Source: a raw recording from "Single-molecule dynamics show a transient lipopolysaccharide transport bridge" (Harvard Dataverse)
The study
The authors label one subunit at a time (LptA, B, C, D or E) of the machine that carries lipopolysaccharide (LPS) from the inner to the outer membrane, and follow single molecules in bacteria (inferred to be live Escherichia coli) by TIRF, which lights only the cell side next to the coverslip.

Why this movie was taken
It is one of many recordings with and without altered Lpt proteins or LPS synthesis. Here cells carry arabinose-inducible extra wild-type LptC, induced according to the file name (dose unknown); uninduced controls exist. Yellow to white: labelled LptC, the inner-membrane-anchored subunit (tag and dye unknown). Blue: cell bodies from one inverted phase-contrast still taken about 39 s earlier and repeated in every frame, so it cannot show change and may be offset. 150 frames, 0.10 s apart, 0 to 15.2 s of a 51 s recording; no stimulus recorded. The field is a spot-rich 30.7 µm square, 0.080 µm per pixel, smoothed, background-subtracted, with fixed contrast and no bleach or drift correction. Spots can vanish by bleaching, blinking or leaving the lit zone; some may be dye on glass. Brightness and spot counts cannot be compared between movies.

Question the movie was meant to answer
How do single labelled LptC molecules behave when extra LptC is induced?

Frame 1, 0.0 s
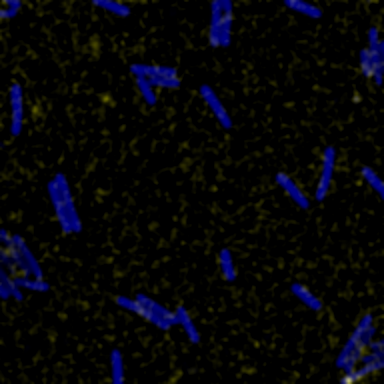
These rod-shaped bacteria, presumably *E. coli*, must keep supplying LPS to their outer membrane. Other work shows that the inner-membrane transporter LptB2FG uses ATP to extract LPS and pass it through LptC to LptA, whose periplasmic bridge reaches LptD/E in the outer membrane. LptC is held by a single transmembrane helix that docks against LptF and LptG. A molecule built into a complete bridge should therefore be almost fixed, tethered to both membranes, whereas a free one should diffuse in the inner membrane. Induced extra wild-type LptC probably competes with the labelled copies for transporter sites, so the test is whether labelled molecules stay put or wander.

At this moment the labelled LptC shows no clear population of bright single spots: most isolated cells carry only faint, patchy signal, with somewhat more in the crowded clusters, including a bright spot at the edge of one. Similar faint grain covers the bare glass, and one of the clearest spots lies outside any cell outline, so weak patches cannot be assigned to LptC with confidence. Fast diffusion during the exposure could also smear molecules into haze. One frame cannot separate bound from mobile LptC; spot persistence and displacement over the next frames must do that.

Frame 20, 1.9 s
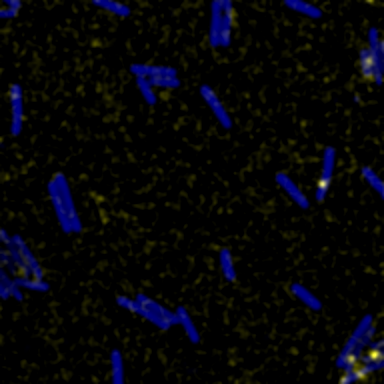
Labelled LptC now gives distinct spots, and the ones that last keep moving slowly instead of sitting rigidly. In the cluster near the upper right, a spot present since about 0.2 s shifts roughly 0.5 µm and returns by 1.6 s, while a second creeps about 0.7 µm along the cell between 1.0 and 1.9 s in small steps, if each is one molecule throughout. A model protein with a single transmembrane helix diffuses at about 0.4 µm²/s in this membrane (PMC4276291), which would typically carry it about half a micron along the cell in 0.3 s. Both spots are therefore slowed, perhaps because LptC rides on the larger LptB2FG, but neither is as fixed as a molecule tied to both membranes should be. Successive molecules visiting one region could look similar.

In the crowded lower-right cluster most spots rearrange, though one LptC stays within about 0.3 µm from 0.2 to 1.0 s. One isolated cell, without a clear spot at 1.6 s, gains one from 1.7 s, bright partway toward a pole at 1.9 s. New synthesis would not show this abruptly; LptC probably entered the lit zone, slowed, or its dye left a dark state. Whether it stays will help distinguish binding from a brief visit.

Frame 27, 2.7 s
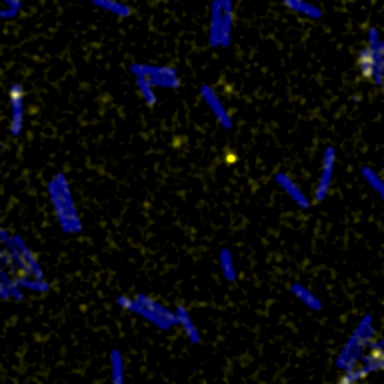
Labelled LptC appears to include both slowly moving and wandering molecules. In the isolated cell noted earlier, the new spot stays within about 0.3 µm until 2.1 s, moves to the nearby pole by 2.4 s, roughly 1 µm in all, remains there at 2.6 s and is gone by 2.7 s. A molecule anchored in a complete bridge should not travel that far, so this one was probably diffusing in the inner membrane, perhaps after leaving LptB2FG; a single track cannot show release. Bleaching, blinking or moving around the pole could explain its loss.

By contrast, the upper-right cluster keeps a bright spot from 2.0 to 2.6 s, at the place the creeping one had just reached. It now slips back by about 0.3 µm, so the earlier creep has slowed and reversed, as slow diffusion of LptC with its transporter would give; its jump in brightness near 2.1 s could also mean that two molecules overlap. In the isolated cell near the left edge, a spot shifts within about 0.6 µm near one pole, so it is less clearly fixed. One lower-right spot recurs within roughly 0.4 µm. The brightest spot at 2.7 s lies on bare glass and is probably stray dye.

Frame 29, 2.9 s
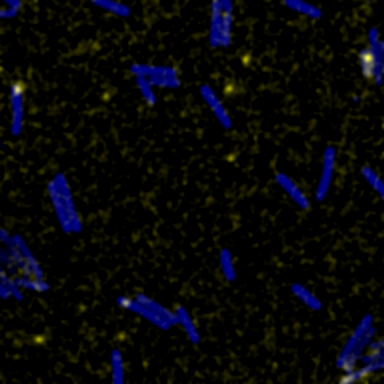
Several labelled LptC molecules stay close to one place, as expected if they are slowed by docking on LptB2FG, although 0.2 s is short. In the upper-right cluster, the spot seen since 2.0 s moves by only about 0.1 µm here, though it has slipped roughly 0.4 µm in all, and a second lies about 1 µm away, clear at 2.7 and 2.8 s but fainter and smeared by 2.9 s. Another spot holds near the end of a cell in the lower-middle group. The signal in the left-edge cell moves about 0.5 µm toward the pole, mostly in the first 0.1 s, so that LptC looks mobile or only loosely held.

The bright lower-right spot barely moves until 2.8 s, then is gone at 2.9 s. LptC may have been released and blurred by diffusion, but bleaching or blinking is at least as likely: the spot on bare glass also fades sharply without moving. Such glass spots also show that staying put does not by itself prove docking.

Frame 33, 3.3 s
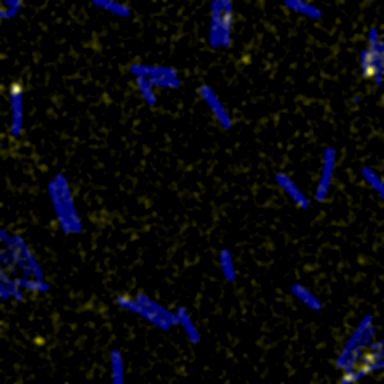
Some labelled LptC is slowed for about a second, but it still creeps. In the upper-right cluster, the spot seen since 2.0 s drifts about 0.35 µm until 3.1 s, less than a free single-helix protein would usually cover yet more than a spot stuck on the glass, which keeps within about 0.15 µm. LptC docked on an LptB2FG that itself moves slowly in the inner membrane, without a completed bridge, would behave this way. It dims sharply at 3.2 s as a spot about 1.2 µm away brightens. Both are visible at 3.1 s, so a second molecule, with the first bleaching or blinking, is simpler than one jump.

In the left-edge cell, LptC now stays near the pole, moving only about 0.25 µm, perhaps mobile first and then captured, although the curved pole can make movement look small. A spot in the upper pair also stays within about 0.3 µm from 3.0 s, while the lower-middle spot fades in place, as bleaching would predict. Signals in the lower-right cluster return and rearrange, too crowded to link.

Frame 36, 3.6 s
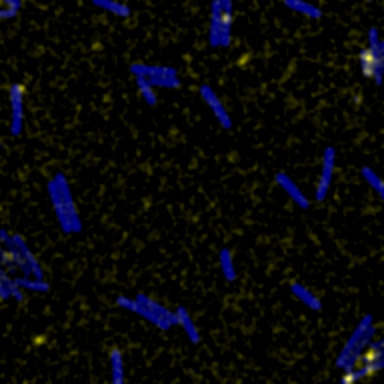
Several labelled LptC molecules remain held at fixed sites, as docking on LptB2FG would predict. In the upper-right cluster, two spots about 1.1 µm apart swap brightness without moving: the recent arrival dims over 0.3 s while the other, probably at the site followed since 2.0 s, brightens again. Since both are visible throughout, a single LptC shuttling between sites is unlikely. The return favours blinking, or a fresh molecule docking there, over the bleaching I suggested earlier. Similarly, LptC in the upper pair fades at 3.4 and 3.5 s and reappears within about 0.1 µm at 3.6 s. In the lower-right cluster, two spots now recur within about 0.2 µm throughout, so some LptC is confined even there.

In the left-edge cell, LptC stays bright at the pole until 3.4 s, then drops abruptly to a faint remnant about 0.4 µm from its 3.3 s position. Bleaching, blinking or release followed by movement around the pole would all fit. Two glass spots also persist in place, so immobility alone cannot establish docking.

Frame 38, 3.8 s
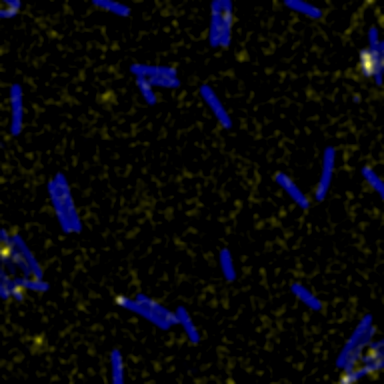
Labelled LptC in the upper-right cluster no longer looks entirely fixed. The signal between the two earlier sites strengthens: its peak shifts about 0.15 µm by 3.7 s and another 0.4 µm by 3.8 s, leaving a weaker shoulder near the upper site. One LptC may have left its docking site and started diffusing, but a third molecule appearing between the two would look similar. My reading that neither spot moves therefore holds only to 3.6 s.

Elsewhere, labelled LptC fades largely in place. In the lower-right cluster the spots dim progressively, and in the upper pair LptC holds position until 3.7 s before almost vanishing. Glass spots dim too, so dye loss or blinking is a simpler explanation than release from LptB2FG. The left-edge polar remnant is gone by 3.7 s.

New signals also emerge. One in the left cluster brightens over 0.2 s within about 0.4 µm, perhaps as LptC slows, and another appears abruptly at a cell pole in the lower-middle group. Neither has yet lasted long enough to indicate binding.

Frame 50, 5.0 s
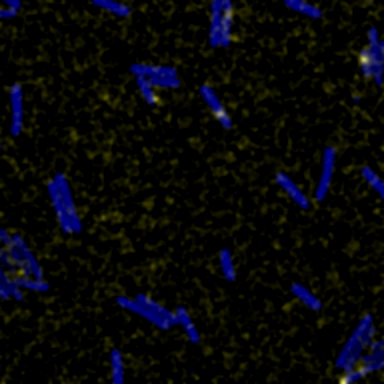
Some labelled LptC is now confined for longer than a brief visit, but not all of it is rigidly fixed. In the left cluster, the spot that emerged earlier lasts until 4.8 s, staying within about 0.5 µm, and is gone by 5.0 s. A glass spot holds within about 0.1 µm until it fades at 4.4 s, so this LptC's wandering probably exceeds localisation error. It could be moving in a restricted region or repeatedly docking with LptB2FG, although it sits at the field edge and molecules could have exchanged.

In the upper-right cluster, LptC occupies one site within about 0.3 µm from 4.4 to 5.0 s, so the diffusion suspected at 3.8 s may have been overlapping molecules. A lower-right spot likewise holds within about 0.2 µm from 4.2 to 4.6 s. Both fit docking.

By contrast, the lower-middle polar signal is lost by 4.0 s, too brief to show binding. An isolated cell shows LptC at 4.4 s and again about 0.3 µm away at 5.0 s; blinking or a new arrival would fit.

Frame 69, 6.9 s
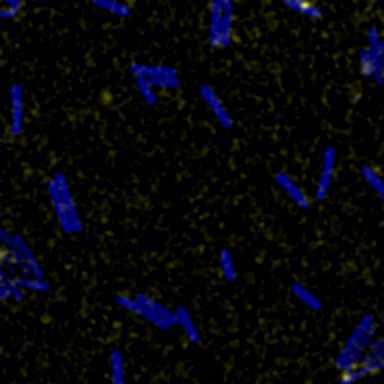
Labelled LptC in the isolated rod above the centre wanders along the inner membrane and then slows. Its signal creeps about 1 µm along the cell from 5.0 to 6.0 s in steps of roughly 0.1–0.3 µm; it is broad at 5.3 s and nearly lost at 5.4–5.5 s, as faster diffusion during the exposure or a brief dark state would produce. From 6.0 to 6.3 s it stays within about 0.2 µm, then is gone by 6.4 s. LptC docking on LptB2FG would slow it in this way, but 0.3 s is too short to tell capture from a chance pause, a replacement during the gap is possible, and bleaching is as likely as release.

In the left-edge cell, LptC recurs from 5.3 to 6.6 s but shifts roughly 0.5 µm away from the pole, suggesting loose confinement rather than anchoring in a complete bridge. LptC in the upper-right rod moves within about 0.6 µm from 6.3 to 6.9 s. The upper-right cluster shows three spots at 5.6 s but none clear at 6.6 s; dye loss or blinking could explain this without unbinding.

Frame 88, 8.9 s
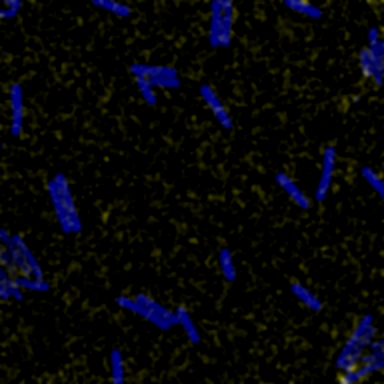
Labelled LptC is mostly slowed over this interval, in stretches of about a second or less that fit docking on LptB2FG but keep creeping, so none looks like a rigid bridge. In the isolated rod above the centre, a spot is absent at 7.5 s, present from 7.7 s, drifts about 0.4 µm toward the near pole and is gone by 8.7 s. It reappears within about half a micron of where LptC was lost from this cell at 6.3 s; the same molecule lighting up again, or a preferred site, would fit. Its loss could be release or bleaching. In the left cluster, LptC holds within about 0.3 µm from 7.2 to 8.0 s, and in the short arm of the V-shaped group a spot shifts about 0.7 µm between 8.1 and 8.8 s, too far for LptC in a complete bridge.

In the upper-right rod, LptC recurs from 6.9 to 8.6 s but ranges over about 0.9 µm, first one way and then back, and dims briefly at 8.2 s, so slow diffusion or successive molecules fit better than a tight hold; this cell is cut by the field edge. One lower-right site brightens, vanishes at 8.6 s and returns nearby, as blinking or repeated docking would produce. A bright flash on bare glass at 7.5 s shows that sudden appearance alone is not evidence of capture.

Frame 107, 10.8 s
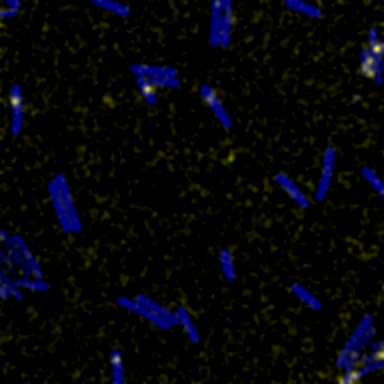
Labelled LptC shows a clear hold in an isolated position, bracketed by movement. In the short arm of the V-shaped group, a spot is faint at 9.5 s, shifts about 0.4 µm, then stays within about 0.25 µm from 9.8 to 10.6 s, and by 10.8 s has moved off again by roughly 0.4 µm. A free single-helix protein could cross most of the cell in that time, so LptC is probably slowed, perhaps docked on LptB2FG for just under a second; successive molecules at one site remain possible. In the bottom rod, LptC is clear from 10.3 s and moves within about 0.7 µm near the pole.

Other LptC is less confined. In the left-edge cell, its signal is compact but shifts about 0.5 µm toward the pole between 10.2 and 10.8 s, suggesting slow or loosely held motion. In the isolated rod above the centre, LptC is back in the same third of the cell as before; by 10.8 s the signal spreads and its peak shifts, as mobile LptC would produce.

Spots appear in several separate cells around 10 s, and the upper-right cluster brightens into overlapping ones. Chance or dye recovery is more plausible than coordinated docking or new synthesis.

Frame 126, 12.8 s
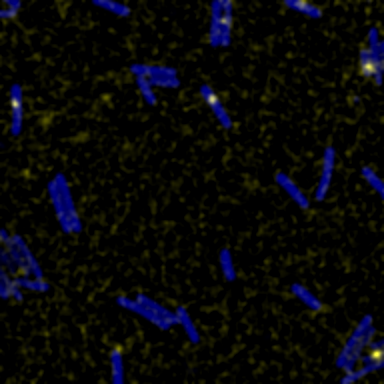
Labelled LptC occupies some regions for a second or more, but it moves slowly within them, so docking on LptB2FG looks likely but rigid anchoring does not. In the upper-right cluster, LptC stays within about 0.3 µm from 11.1 to 12.2 s while neighbouring spots come and go; the signal then dims and lies about 0.4 µm away by 12.8 s. In the left-edge cell, LptC is near its 10.8 s position until 11.0 s, moves roughly 0.5 µm away from the pole by 11.3 s and partly returns before fading at about 12.2 s, then reappears in the same region by 12.8 s. This to-and-fro fits slow diffusion, with blinking or a second molecule at the end. LptC in the isolated rod above the centre also dims and recovers, ranging over about 0.6 µm.

The hold in the V-shaped group's short arm ends with movement: LptC travels another 0.4 µm, spreads along the cell at 11.1 s and is gone by 11.2 s, hinting at release, though bleaching could finish it. In the bottom rod, LptC moves about 0.5 µm toward the pole from 10.8 to 11.0 s as it dims, and reappears near that place from 11.8 s, so it moved first and then probably blinked or was replaced. A glass spot also persists, still limiting the case for docking.

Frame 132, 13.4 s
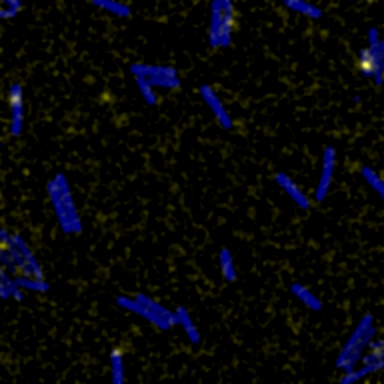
Labelled LptC in the left-edge cell is loosely held rather than rigidly anchored: its spot stays compact but creeps about 0.4 µm toward the near pole, dimming by 13.3 s. It had moved the other way about two seconds earlier, so slow diffusion is more likely than directed transport. LptC carried on a slowly moving LptB2FG without a complete bridge would fit, as would overlapping molecules.

In the upper-right cluster, LptC stays within about 0.3 µm of its 12.8 s position, dimming at 13.3 s and brightening nearby at 13.4 s. A second spot about 1.1 µm away flares at 13.0 and 13.1 s while the first remains visible, so these are probably separate molecules. The bottom-rod LptC also stays within roughly 0.4 µm of its pole.

LptC in the isolated rod above the centre almost vanishes within 0.1 s without visible spreading, so bleaching or blinking is simpler than release. In the right-hand curved rod, a spot lasts only one frame at 13.3 s, too brief to indicate docking.

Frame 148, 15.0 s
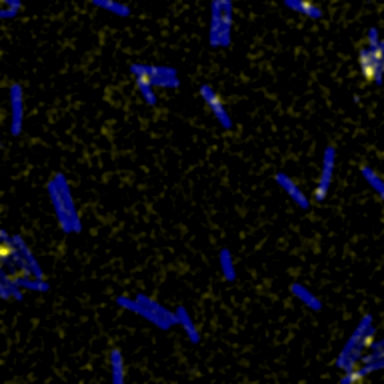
Labelled LptC now shows one of its longer tracks in an isolated cell, in the left-edge rod. Its spot brightens again by 13.7 s and persists to 14.5 s, creeping about 0.4 µm toward the pole, then nearly vanishes by 14.7 s. That supports LptC on a slowly moving LptB2FG better than a rigid two-membrane bridge, although its abrupt loss could be bleaching.

New LptC spots appear within about 0.2 s of each other, from 14.3 to 14.5 s, in the V-shaped group, the isolated rod above the centre and the right-hand curved rod. The first moves roughly 0.5 µm by 14.7 s, is lost at 14.8–14.9 s and is back at 15.0 s; the curved-rod spot stays within about 0.3 µm; and the isolated-rod spot shifts roughly 0.4 µm between 14.5 and 15.0 s. All are slower than a free single-helix protein, and none is fixed. With so many spots coming and going, their near-simultaneous start may be chance; dye recovery would also explain it better than coordinated capture.

In the left cluster, LptC disappears at 14.2 s and returns brighter about 0.4 µm away, so a different molecule is plausible. The bottom rod's polar LptC returns at 14.5 s and remains faint near its earlier place.

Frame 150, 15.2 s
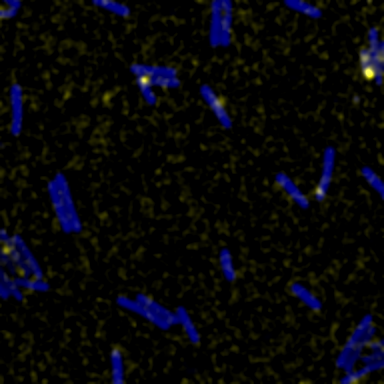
Labelled LptC ends the interval in the same mixture of slow and less tightly held molecules. In the V-shaped group, its spot stays within about 0.1 µm and brightens from 15.0 to 15.2 s, but after the recent gap this is too short to show docking. The right-hand curved rod keeps LptC within about 0.2 µm here, and within about 0.3 µm over the 0.7 s since it appeared, which fits LptC slowed by LptB2FG. In the isolated rod above the centre, LptC creeps about 0.3 µm and grows dimmer and more diffuse, suggesting looser confinement, although a fainter spot is also harder to locate.

Other LptC signals end with little movement: one in the left cluster fades progressively, and those in the upper-right rod and lower-right cluster drop sharply. Bleaching or blinking is simpler than release. In the upper-right cluster, one site dims at 15.1 s and flares within about 0.2 µm at 15.2 s, so dye recovery or a second molecule is likely.

Overall, these cells show repeated slow, locally confined motion plus some larger movements; without matched uninduced controls, neither can be attributed to extra LptC.

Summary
LptC, anchored in the inner membrane by one helix, passes LPS from LptB2FG to LptA, whose periplasmic bridge reaches LptD/E. A complete bridge should nearly fix LptC, whereas unbound LptC should diffuse.

Labelled LptC gave few clear spots at 0.0 s and distinct ones from about 0.2 s. In the upper-right cluster one crept about 0.7 µm (1.0–1.9 s), then slipped back about 0.35 µm (2.0–3.1 s). In the curved rod LptC travelled about 1 µm to a pole by 2.4 s. In the isolated rod above the centre it moved about 1 µm (5.0–6.0 s), paused, vanished, and LptC then reappeared repeatedly in the same third of the cell. In the V-shaped group's short arm it stayed within about 0.25 µm (9.8–10.6 s), then moved off and disappeared. LptC in the left-edge rod crept to and fro, lastly about 0.8 µm poleward (12.8–14.5 s). Bleaching, blinking and release could all have ended these tracks.

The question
Partly. With extra LptC induced, the LptC that can be followed is mostly slow but not fixed. Across 22 cell tracks of at least eight frames, the typical spread over 0.8 s was about 0.17 µm, against 0.05–0.07 µm for two spots stuck on glass, and no cell track was as still as the stillest glass spot. Apparent diffusion was near 0.08 µm²/s, below the 0.4 µm²/s of a single-helix model protein (PMC4276291). That fits LptC riding on LptB2FG without a complete bridge, but faster molecules blur out or cannot be linked, so the population may be more mobile. The tightest confinement outside the crowded clusters is at 9.8–10.6 s; the clearest movements are at 2.1–2.4 and 5.0–6.0 s.

The movie cannot give bound fractions or binding lifetimes, nor show that extra LptC displaces labelled copies. One uninduced recording, measured alike, did contain very still spots in cells, but about as densely on its glass, so it does not settle the comparison. Matched controls, many tracks and a bleaching rate are needed.

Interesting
1. LptC in the left-edge rod creeps about 0.8 µm poleward (12.8–14.5 s), after moving away from the pole at 5.3–6.6 and 11.0–11.3 s. The reversals suggest slow diffusion, perhaps on a mobile LptB2FG, rather than directed transport. Confidence is moderate for the motion and low for its partner. Two-colour tracking with LptB, or LptA depletion, would test this.

2. LptC in the V-shaped group's short arm goes from moving to held to moving (9.6–11.1 s), possibly docking and release within about a second. Confidence is low, because this is one track. Faster tracking, with an LptC mutant that cannot dock, should show whether such pauses disappear.

3. In the isolated rod above the centre, LptC returns to one region about 1 µm long at 7.7–8.6, 9.4–9.8, 10.4–12.8 and 14.4–15.2 s, while the far half stays dark. This could be a lasting transporter site. Confidence in the recurrence is moderate; in this cause, low, because one blinking molecule or uneven contact with the lit zone would do the same, and spots on bare glass also return in place. Co-imaging LptD, and blinking in fixed cells, would separate these.

